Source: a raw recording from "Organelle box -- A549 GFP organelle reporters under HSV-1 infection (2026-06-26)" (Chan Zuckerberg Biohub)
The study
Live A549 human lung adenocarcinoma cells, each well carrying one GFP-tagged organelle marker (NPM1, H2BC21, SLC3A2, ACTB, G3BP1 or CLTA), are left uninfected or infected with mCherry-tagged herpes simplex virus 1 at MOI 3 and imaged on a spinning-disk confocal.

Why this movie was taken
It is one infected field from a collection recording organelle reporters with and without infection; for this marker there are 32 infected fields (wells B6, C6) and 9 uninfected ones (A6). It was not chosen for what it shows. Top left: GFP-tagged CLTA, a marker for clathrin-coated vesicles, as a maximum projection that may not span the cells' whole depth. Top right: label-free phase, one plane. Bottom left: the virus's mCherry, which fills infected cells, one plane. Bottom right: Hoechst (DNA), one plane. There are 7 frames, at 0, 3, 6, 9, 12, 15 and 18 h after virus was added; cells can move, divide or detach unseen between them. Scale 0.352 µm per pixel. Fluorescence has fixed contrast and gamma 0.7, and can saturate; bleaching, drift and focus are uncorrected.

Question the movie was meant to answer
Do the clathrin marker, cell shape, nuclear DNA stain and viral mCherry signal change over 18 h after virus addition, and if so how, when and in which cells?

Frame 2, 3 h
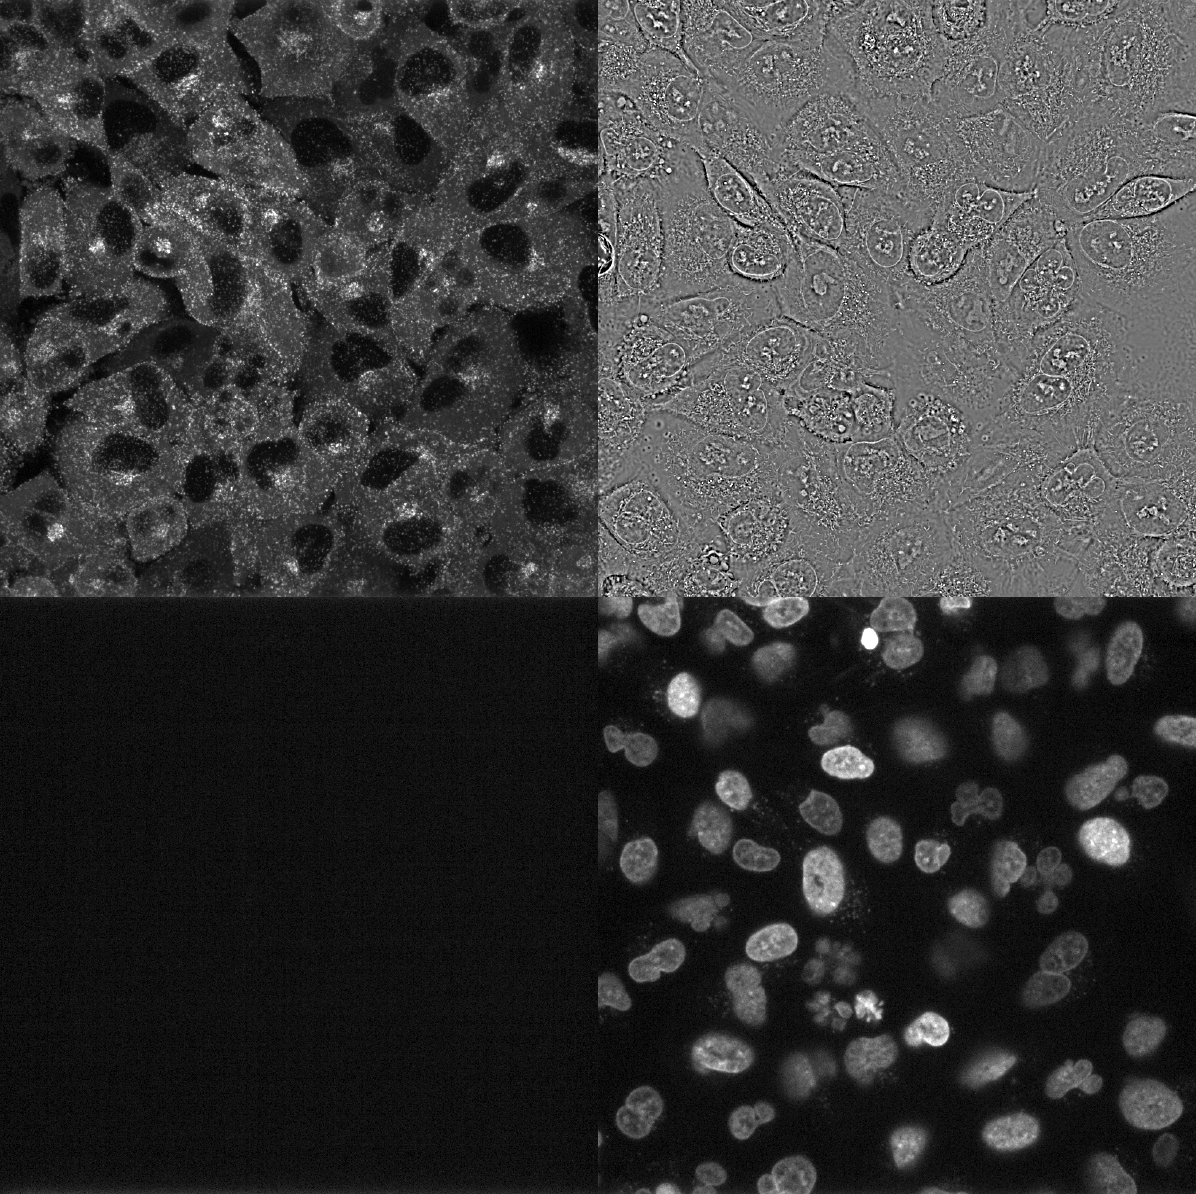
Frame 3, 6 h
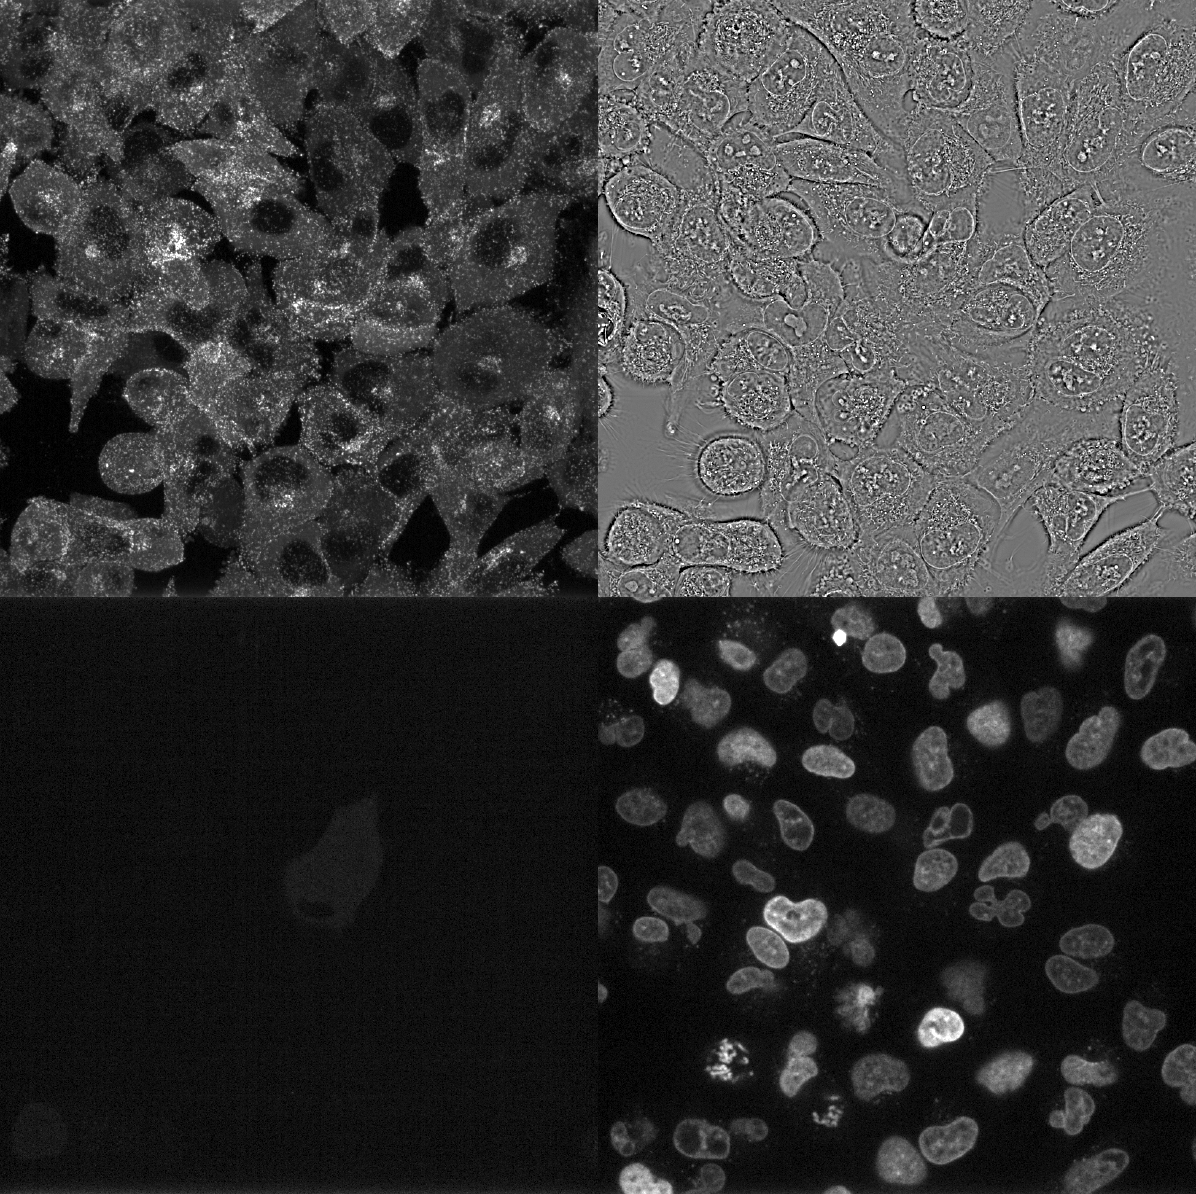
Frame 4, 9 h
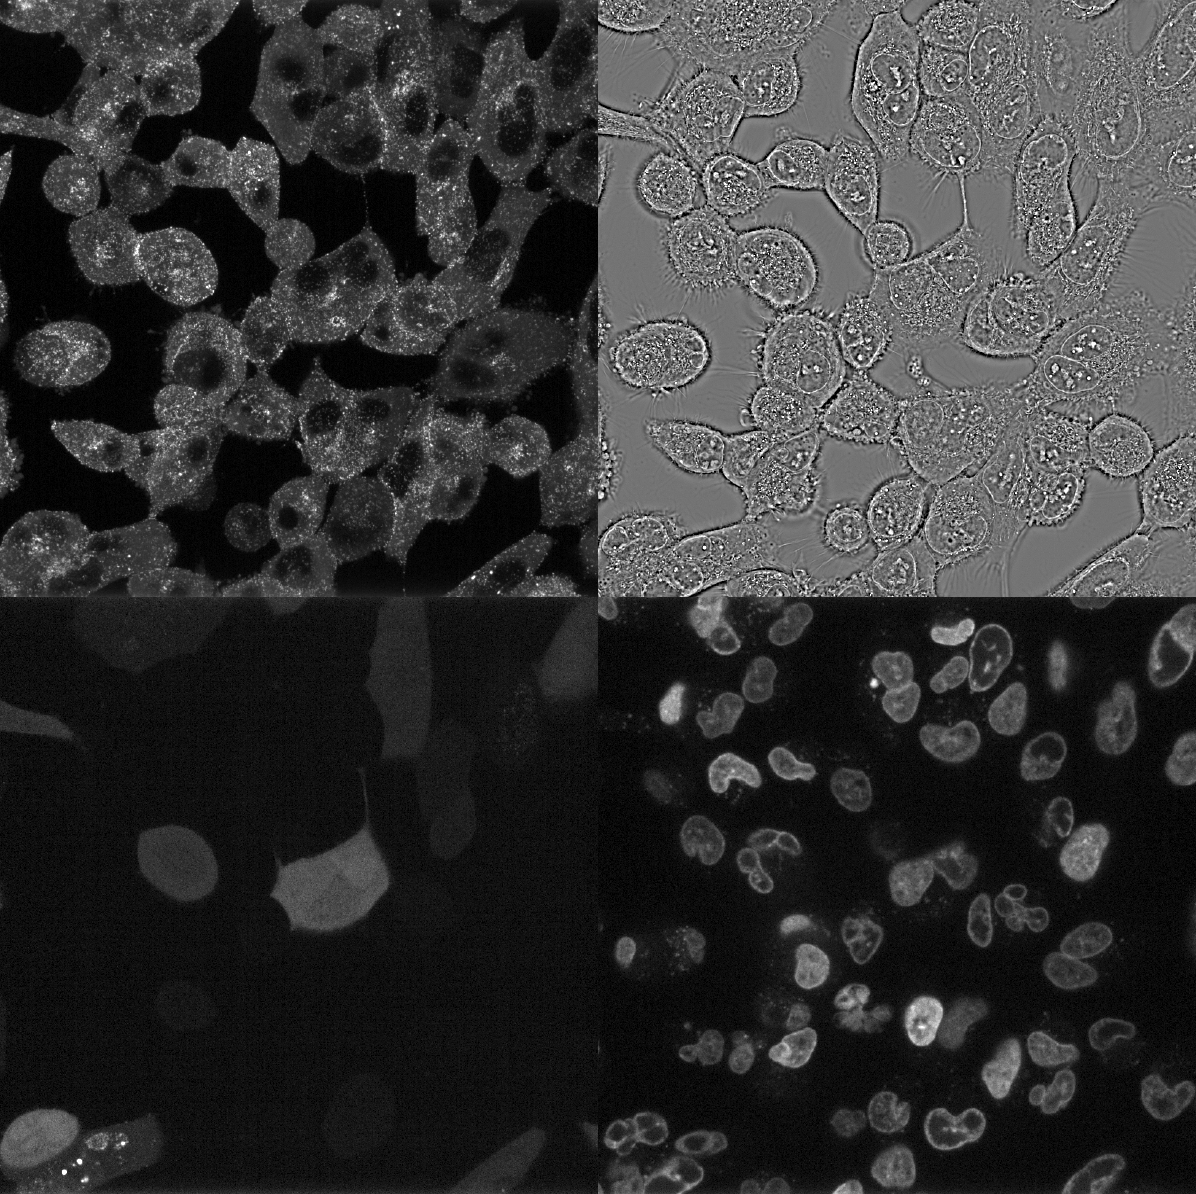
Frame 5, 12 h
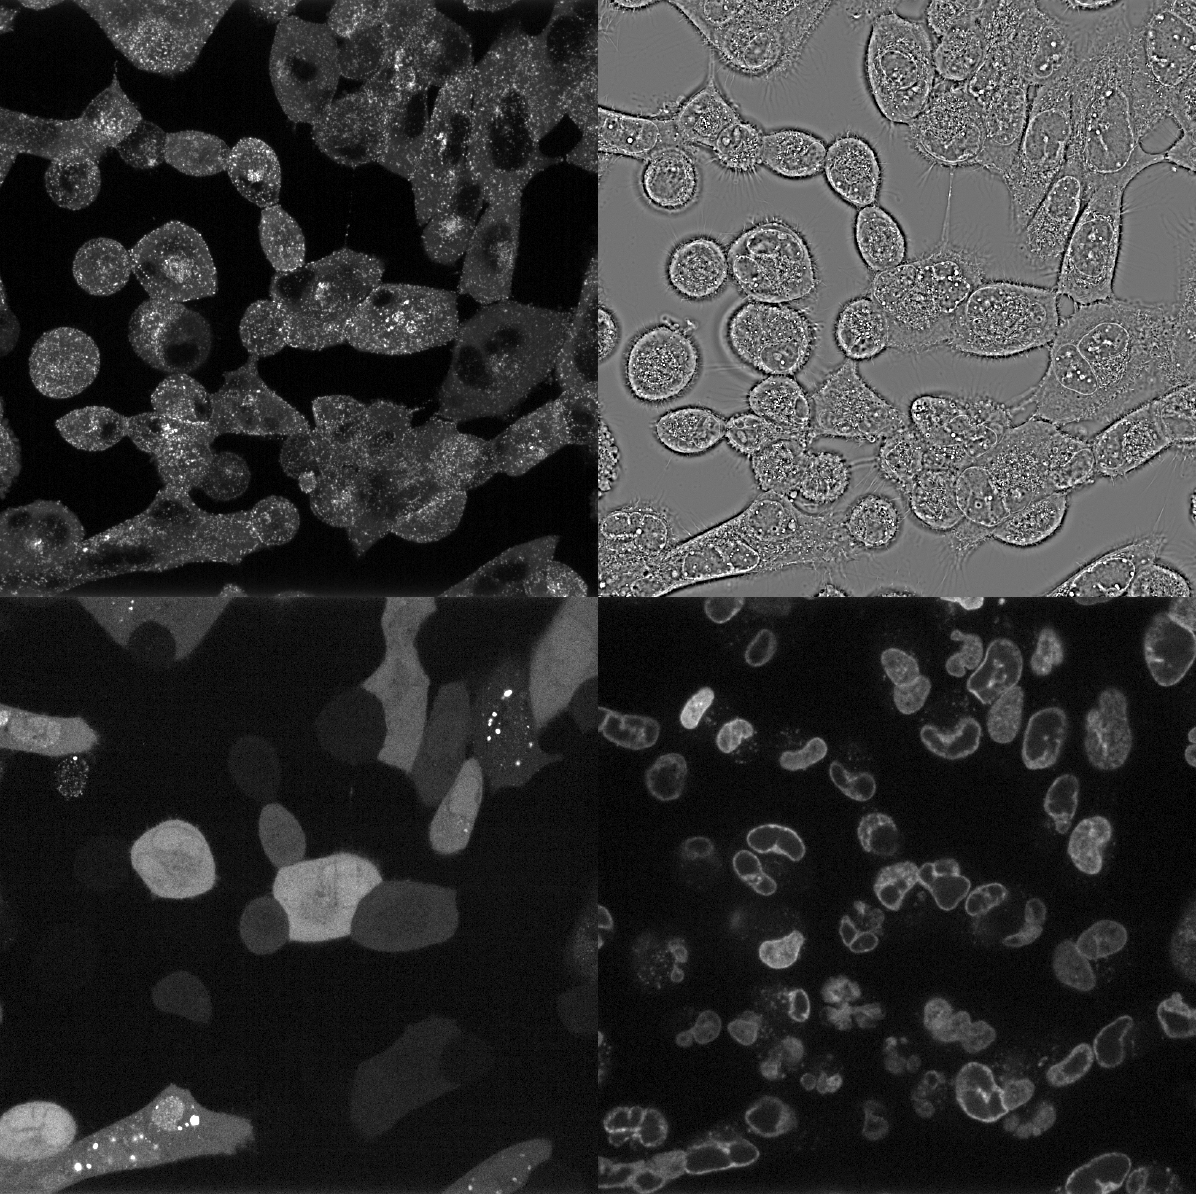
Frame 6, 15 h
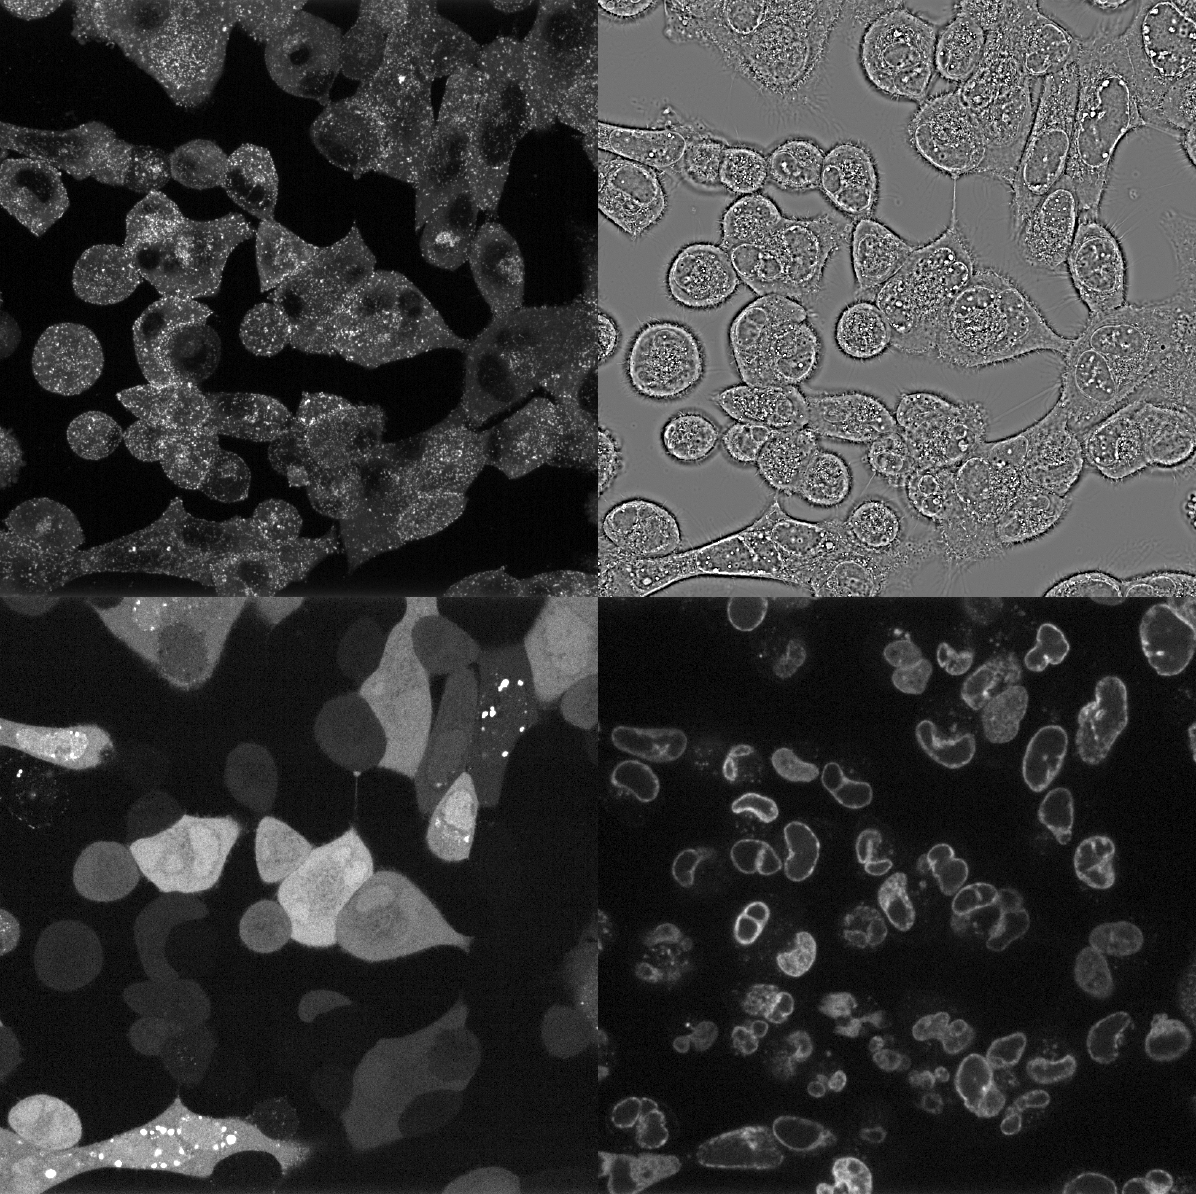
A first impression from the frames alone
Retraction and hollow nuclei appear before detectable viral mCherry. Frames: cover falls from about 98% to 72% between 3 and 9 h while most cells are mCherry-dark or barely positive. By the notes' counts, about one in six nuclei of dark cells is hollow at 9 h, against none in the uninfected fields examined, and some rounded dark cells become positive later. Known: HSV-1 replication compartments displace chromatin, and early viral proteins act before late ones. Inference: the reporter lags cytopathic change, so mCherry misstages cells; stress from infected neighbours, or incoming virus acting without reporter expression, are the alternatives.

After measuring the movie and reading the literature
Cell sheet opens before most cells glow red
In lung cells given a red-tagged herpes virus, gaps open between cells by 6 to 9 hours while most cells bordering those gaps show no measurable red, but their nuclei usually hollow out in the same 3-hour step as the red appears or later, not before it.

The decisive tests are missing: no early viral protein was stained, and no inactivated-virus or density-matched mock well exists here. What follows is timing, not cause.

Retraction. The layer opens as described: cover falls from 0.987 at 3 h to 0.730 at 9 h with similar numbers of nuclei. Three other infected fields do the same and two uninfected ones spread. At 6 h 216 of 233 nuclei are mCherry-dark, at 9 h 139 of 228. Measuring the gaps directly, 96-99% of their edge at 6 h and 74-79% at 9 h belongs to dark cells, in all four infected fields. So gaps open beside cells without measurable virus reporter. Single-cell areas support this less well. From 3 to 9 h, 29 of 55 dark cells fell below 0.8 of their territory, against 14 of 30 positive and 6 of 23 control cells; but only two of four fields differ from controls alone, B6_2 does not, and crowded controls at 12-18 h shrink almost as often (11 of 33; p=0.31). That measure cannot separate crowding from retraction. Crowded controls, however, keep full cover.

Hollow nuclei. The first reader overstated the order. With a strict core-to-rim measure 12 of 139 dark nuclei at 9 h are hollow, not one in six, against 3 of 345 in controls; the fraction depends on the cut-off. Among faintly positive cells it is 19 of 38. In tracks that show both changes, 45 of 74 show them in the same 3-hour interval, 22 show mCherry first and 7 hollowing first. One of 92 tracks, in the main field, is hollow from 9 to 18 h and never red.

Explanation. Asynchronous infection with a reporter that becomes measurable after the first shape change fits best, since nearly every cell is positive by 18 h. It is inferred. Bystander effects remain open: dark cells near positive ones shrink slightly more, and cells that stay dark shrink no less than those about to light up.

Processing. Phase shows the same gaps, so the GFP projection did not create them. 'Dark' means below detection in one plane at fixed contrast.

Prior work. No paper comes with the record. The nearest opened, PMC7948757, ties rounding to the appearance of late gC-mCherry; PMC6832731 shows marginalisation concurrent with replication-compartment growth. What is left is the timing for this reporter in these cells. Practically, an mCherry-dark cell at 6-9 h here should not be assumed uninfected; nor is it shown to be infected. The single silent hollow cell is worth looking for in the remaining infected fields.

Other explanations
1. Bystander retraction (pulling, signalling, lost contacts). For: dark cells near positive ones shrink slightly more (rho 0.29, p=0.03); cells still dark at 12 h give 0.71 (n=20) against 0.79 (n=23) for those about to turn positive (p=0.27). Against: at 6 h gaps form when positive cells are only 17/233 nuclei. About 30% as a main contributor; later positivity could be secondary infection.
2. Incoming virion proteins without new expression: untested, about 15% as a contributor.
3. Density, handling or light: infected fields start near-confluent (54-67 nuclei), controls at 22-26. Crowded controls lose territory per cell, but A6_3 at 12-18 h stays 0.99-1.00 covered and has no hollow nuclei. Explains the area ratios in part, not the gaps. About 10% for the gaps.
4. Focus: Hoechst is one plane and rounding changes the section. Could explain mild rimming in dark nuclei (median 0.95 to 0.87 in the main field by 6 h), not deep hollowing.
5. mCherry missed by its single plane: unlikely where the nucleus of the same cell is in focus, but not excluded for each cell.

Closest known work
Nearest: PMC7948757 (opened, passages). eYFP-ICP0/gC-mCherry HSV-1 in HFF; asynchronous; cells start to round at stage 3, when late gC-mCherry appears. Same: reporter staging, asynchrony. Differs: rounding is tied to a late reporter with the early one already on.
PMC6832731 (opened, passages): EYFP-ICP4 HSV-1 with Hoechst in Vero and B cells; compartment enlargement and chromatin marginalisation are concurrent.
PMC6249643 (opened, passages): HSV-1-GFP in HeLa, CPE from 8-10 h; passages read give no per-cell order.
PMC10317221 (opened, passages): VP22-null virus gives GFP without CPE; CPE attributed to late protein synthesis.
PMC6570482 (opened, passages): ICP4 onset mostly 1-4 h, later peaks at 8 and 11 h, abortive cells.
PMC10374626 (opened, passages): signalling changes in uninfected neighbours, supports rival 1.
PMC5671993 (abstract only): onset varies by more than 3 h.
Left as new: only the relative timing for this reporter in CLTA-tagged A549, and one silent hollow cell.

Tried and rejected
Hollow-dark at 9 h as a predictor of imminent mCherry: 6/11 vs 22/57 solid-dark positive at 12 h, intensity p=0.25, not supported. Second candidate silent hollow nucleus (y168 x191): on inspection largely filled, rejected. B6_2 has a dark hollow nucleus at 15 h only and a track hollow at 18 h only: too brief to count. Area per dark nucleus from field totals mixes segmentation error with retraction. Tracked territory ratios: my first reading of them as decisive was withdrawn after the crowded-control test. 6->9 h ratio was NaN in a check, recomputed in a check (dark 0.76, n=68, vs control p=0.052).
Could processing produce it? The GFP maximum projection may miss thin edges and so exaggerate gaps, but phase shows the same gaps and a phase-texture cover falls too (0.98 to 0.86). Gamma was inverted before measuring mCherry and Hoechst; faint signal below the black point is lost, so 'dark' means below this movie's detection. Single planes can hide mCherry or mimic mild rims. Three-hour sampling hides order within 'same interval'. Nuclear links are nearest-neighbour and were checked by eye only for a few cells. Saturation is negligible.

